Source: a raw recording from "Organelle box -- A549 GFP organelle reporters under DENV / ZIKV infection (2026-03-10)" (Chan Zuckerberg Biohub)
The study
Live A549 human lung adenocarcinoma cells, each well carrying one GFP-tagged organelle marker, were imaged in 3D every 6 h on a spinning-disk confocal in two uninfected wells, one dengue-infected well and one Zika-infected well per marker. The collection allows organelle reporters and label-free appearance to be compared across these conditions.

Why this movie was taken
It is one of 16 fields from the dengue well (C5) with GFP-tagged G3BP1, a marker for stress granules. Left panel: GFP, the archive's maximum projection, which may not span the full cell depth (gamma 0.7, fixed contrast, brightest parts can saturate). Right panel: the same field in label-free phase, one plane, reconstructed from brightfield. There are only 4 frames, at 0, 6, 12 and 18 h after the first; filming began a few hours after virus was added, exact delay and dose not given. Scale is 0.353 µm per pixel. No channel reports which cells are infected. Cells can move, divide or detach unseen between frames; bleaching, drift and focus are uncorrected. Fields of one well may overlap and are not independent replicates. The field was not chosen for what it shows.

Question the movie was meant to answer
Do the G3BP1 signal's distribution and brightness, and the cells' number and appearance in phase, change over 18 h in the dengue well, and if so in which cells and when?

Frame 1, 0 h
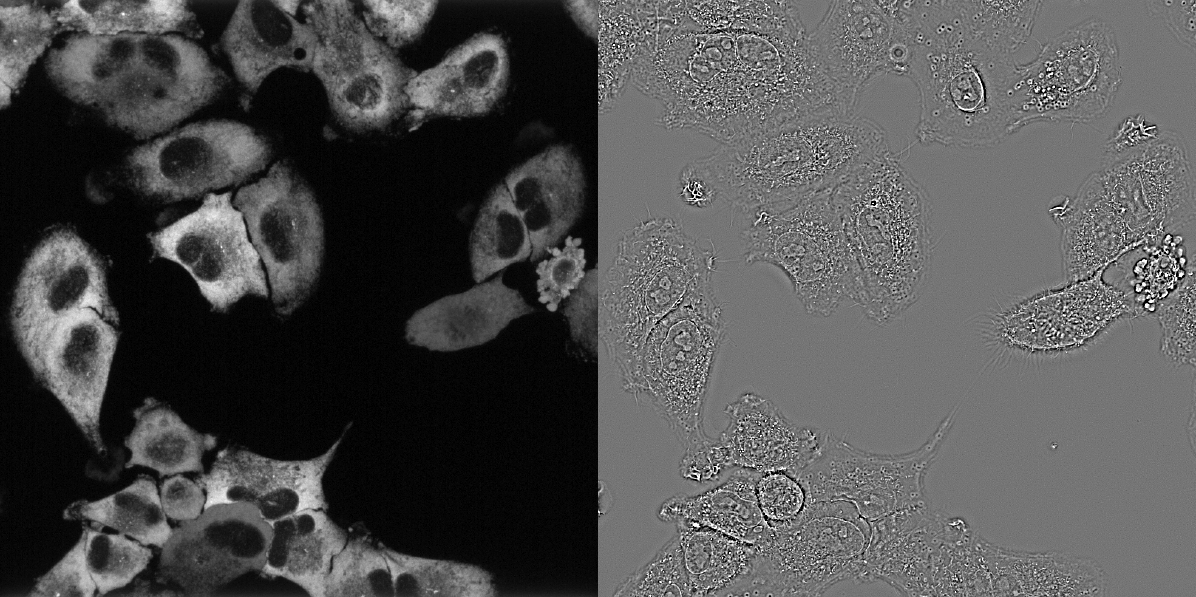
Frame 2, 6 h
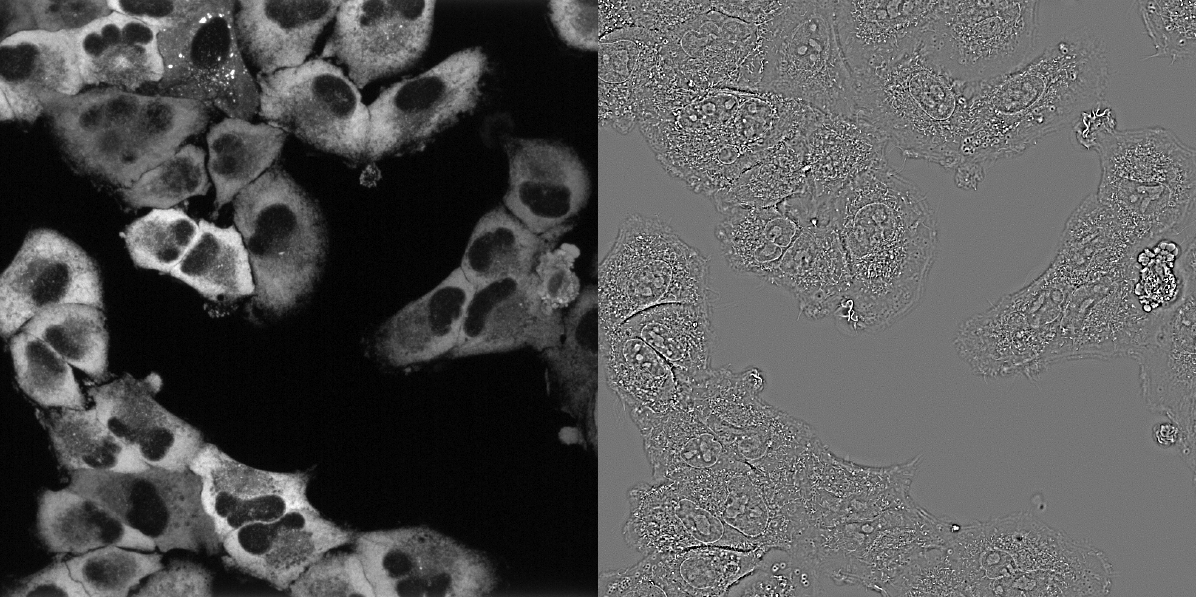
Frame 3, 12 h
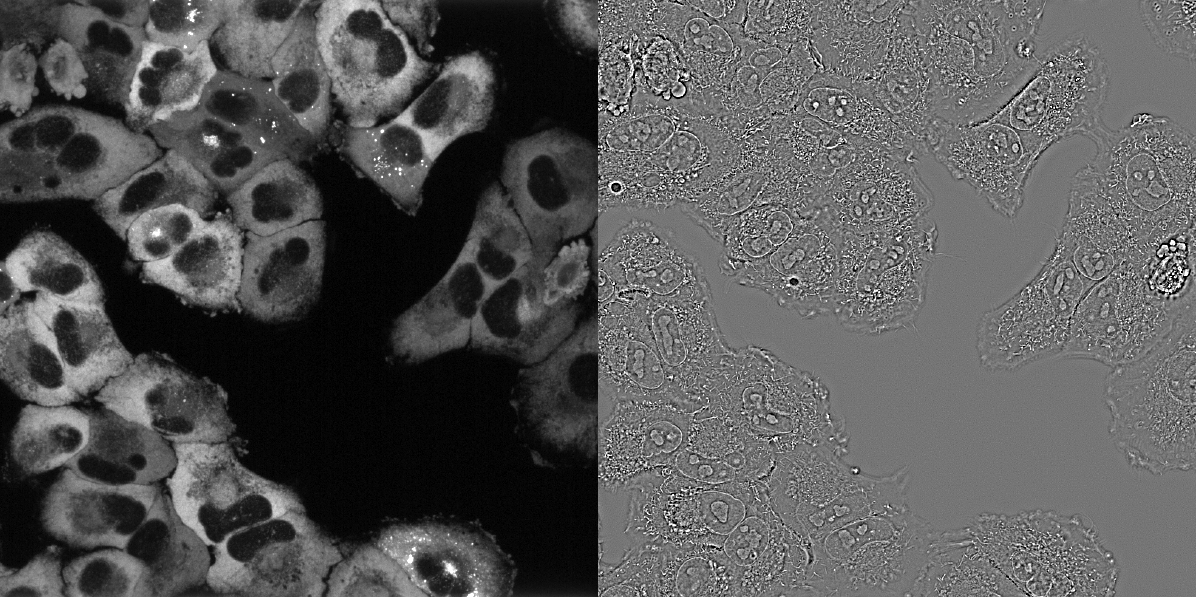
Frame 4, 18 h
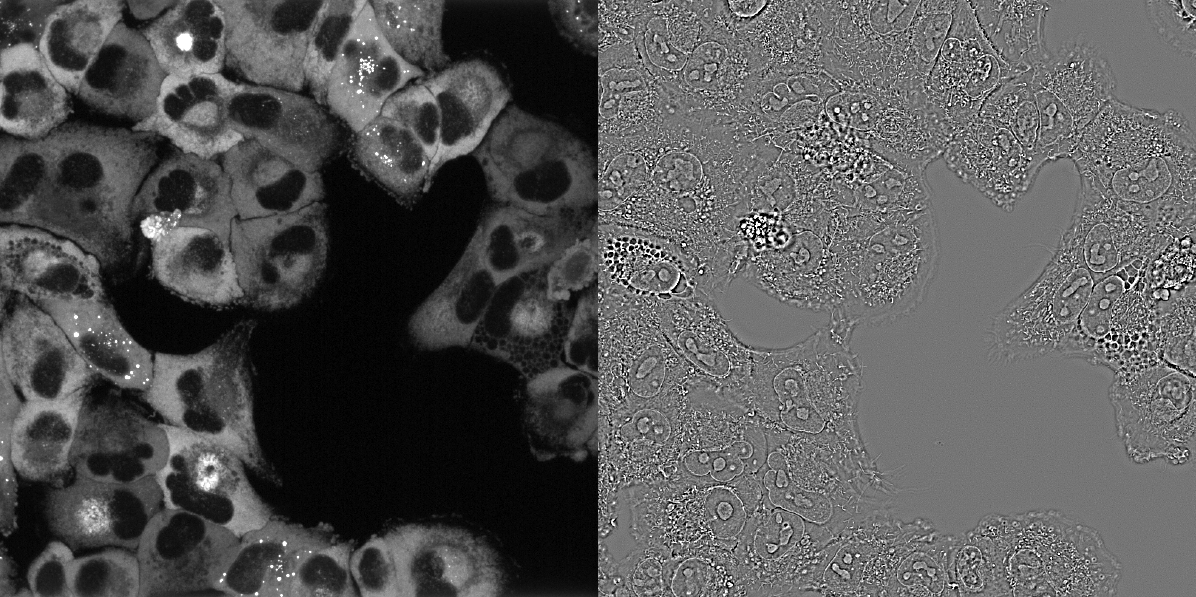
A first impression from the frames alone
G3BP1 gathers into a juxtanuclear rosette with a G3BP1-poor core, at the site of an earlier smooth patch. Seen: at 12 h the lobed-nucleus cell has a smooth, round, slightly bright G3BP1 zone in the nuclear concavity. At 18 h the same place holds a bright granular ring around a dark centre. A neighbour has a radial, finely granular cluster without a clear hole, possibly the same structure at another stage or viewed differently. Established: stress granules are usually scattered droplets, whereas flaviviruses build perinuclear membrane compartments and aggresomes form around the centrosome. Inference: G3BP1 is being recruited around an organised organelle centre, either a viral replication compartment or the microtubule-organising centre, and the smooth patch is its precursor. The hollow core and the patch-to-ring order are the points worth testing.

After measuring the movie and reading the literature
Stress-granule protein gathers beside nuclei in dengue well
By 18 h, seven cells across three fields of one dengue-treated well had packed the stress-granule protein G3BP1 into a dense mass beside the nucleus; only one mass was a closed ring with a dark hole, and whether the virus directs this is untested.

Not tested, and not testable here: which cells are infected, whether viral membranes or a centrosome lie at these sites, and the structure in depth. No blind count was made, and all dengue fields come from one well.

What is seen is solid. At 18 h cell A has a granular G3BP1 ring about 10 um across with a core about 2.6 um wide. The core is at 0.12, the ring about 0.65 and sampled bulk cytoplasm 0.44-0.56. Cell B has a granular cluster without a clear hole; its zone tripled (0.16 to 0.50) while sampled cytoplasm fell from 0.31 to 0.10. A's cytoplasm did not clearly fall, so draining of the diffuse pool is shown in 1 of 2 cells measured.

By eye, dense juxtanuclear masses occur at 18 h in 7 cells across 3 of 3 dengue fields, and in 0 of 1 Zika and 0 of 2 uninfected fields. Only 1 of 7 is a closed ring. Zika cells do have granules clustered near nuclei, which favours ordinary granules collecting at the cell centre.

The proposed patch-to-ring order fails as a rule. Two of 5 masses with an inspected earlier frame followed a faint smooth zone; three did not. Of three patches followed in the main movie, one became a ring and two stayed smooth; another site seemed to go from granular cluster to smooth patch. A's patch was also dimmer than its bulk cytoplasm and may be the normal organelle-rich cell centre.

My preferred cause, recruitment to the perinuclear replication region, is inference at about 0.45. It rests on published Zika and JEV findings and on matching compartment size. Granules or an aggresome at the microtubule-organising centre stands at about 0.35.

Maximum projection is unlikely to make the dense masses, but it can hide holes and cannot separate ring from column; a closed shell is disfavoured only if the projection covers the structure. Saturation and gamma do not explain A's core. With frames 6 h apart, cell identity and order are inferred.

The record does not report this. The nearest opened paper, PMC6613768, already places G3BP1 at Zika replication sites in fixed cells. What is left as new is its live appearance in a dengue well and one hollow example, a new case of a known kind. Deciding tests: dsRNA/NS3, gamma-tubulin and p62 staining, the z-stack, and a blind count over all 61 fields.

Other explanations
1. Stress granules or an aggresome gathering at the microtubule-organising centre (about 0.35). For: position, radial texture, juxtanuclear granule clusters in Zika, tiny juxtanuclear foci in uninfected cells. Against: the 2.6 um hole is wider than a centrosome, though a pericentriolar zone could fit. Needs gamma-tubulin and p62; cannot be run.
2. General late stress or degeneration (about 0.15). For: vacuolated cells and debris in the field. Against: A and B look intact in phase.
3. Hole from a vacuole, droplet or nuclear lobe. Possible for the hole alone; no phase rim seen, but phase is a single plane.
4. Projection overlay of granules at different depths: unlikely (under 0.05) for the mass, since the signal is locally concentrated and cytoplasm falls in B. Projection could still alter shape: it can fill a hole, as perhaps in B, and cannot tell ring from column. A hole under full-depth maximum projection disfavours a closed shell, but the projected range is unknown.
5. Saturation, gamma or drift: excluded for A's core and B's opposite changes. Focus or cell thickness is not excluded for cytoplasm levels.
6. The smooth patch is the normal Golgi/ER-rich cell centre: plausible. A similar zone in a Zika cell did not become a mass.

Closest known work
Nearest: PMC6613768 (passages opened). Zika in fixed Huh7 cells; G3BP1 diffuse in mock, strongly colocalised with dsRNA/NS5 sites. Same: G3BP1 gathers at flavivirus sites. Differs: Zika, fixed; no ring or time order in passages read.
PMC8857493 (passages opened): JEV, Huh7, mCherry-G3BP, VCP inhibitor; G3BP puncta overlap dsRNA and lie beside NS3-marked membrane. Differs: JEV, drug-treated, fixed.
PMC10754076 (passages opened): live ER reporter; Zika ER clusters converge into perinuclear compartments of 50-300 um2. Differs: ER, not G3BP1.
PMC4081823 (passages opened): dengue-2 RNA colocalises with G3BP1 in puncta. Differs: no juxtanuclear mass in passages read.
PMC9033585 (abstract only): aggresomes grow from an initial HSP27 ring at the centrosome; supports the rival.
PMC7019544 (abstract only): Sindbis capsids early at one perinuclear site with TIA1, YBX1, VCP; different virus and stage.
Left as new: live appearance of dense juxtanuclear G3BP1 masses in a dengue well (7 cells) and one hollow example.

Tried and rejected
Two annulus-contrast detectors found known masses but ranked thick cytoplasm in uninfected cells equally high, so they do not separate conditions. An absolute-brightness detector gives 18 h hits of 4/6/2 in dengue (A twice, K debris), 0 Zika, 1 (edge cytoplasm) and 0 uninfected; it misses B, includes edge cytoplasm, and at 0-6 h gives many hits in every condition except sparse uninfected1. It therefore supports the contrast at 18 h only. The core measurement for F landed in the nucleus and was discarded; F is by eye. Against my reading: A's cytoplasm not clearly depleted, 3 of 5 masses without a patch, 2 of 3 patches not progressing, one apparent reverse sequence, none in Zika.

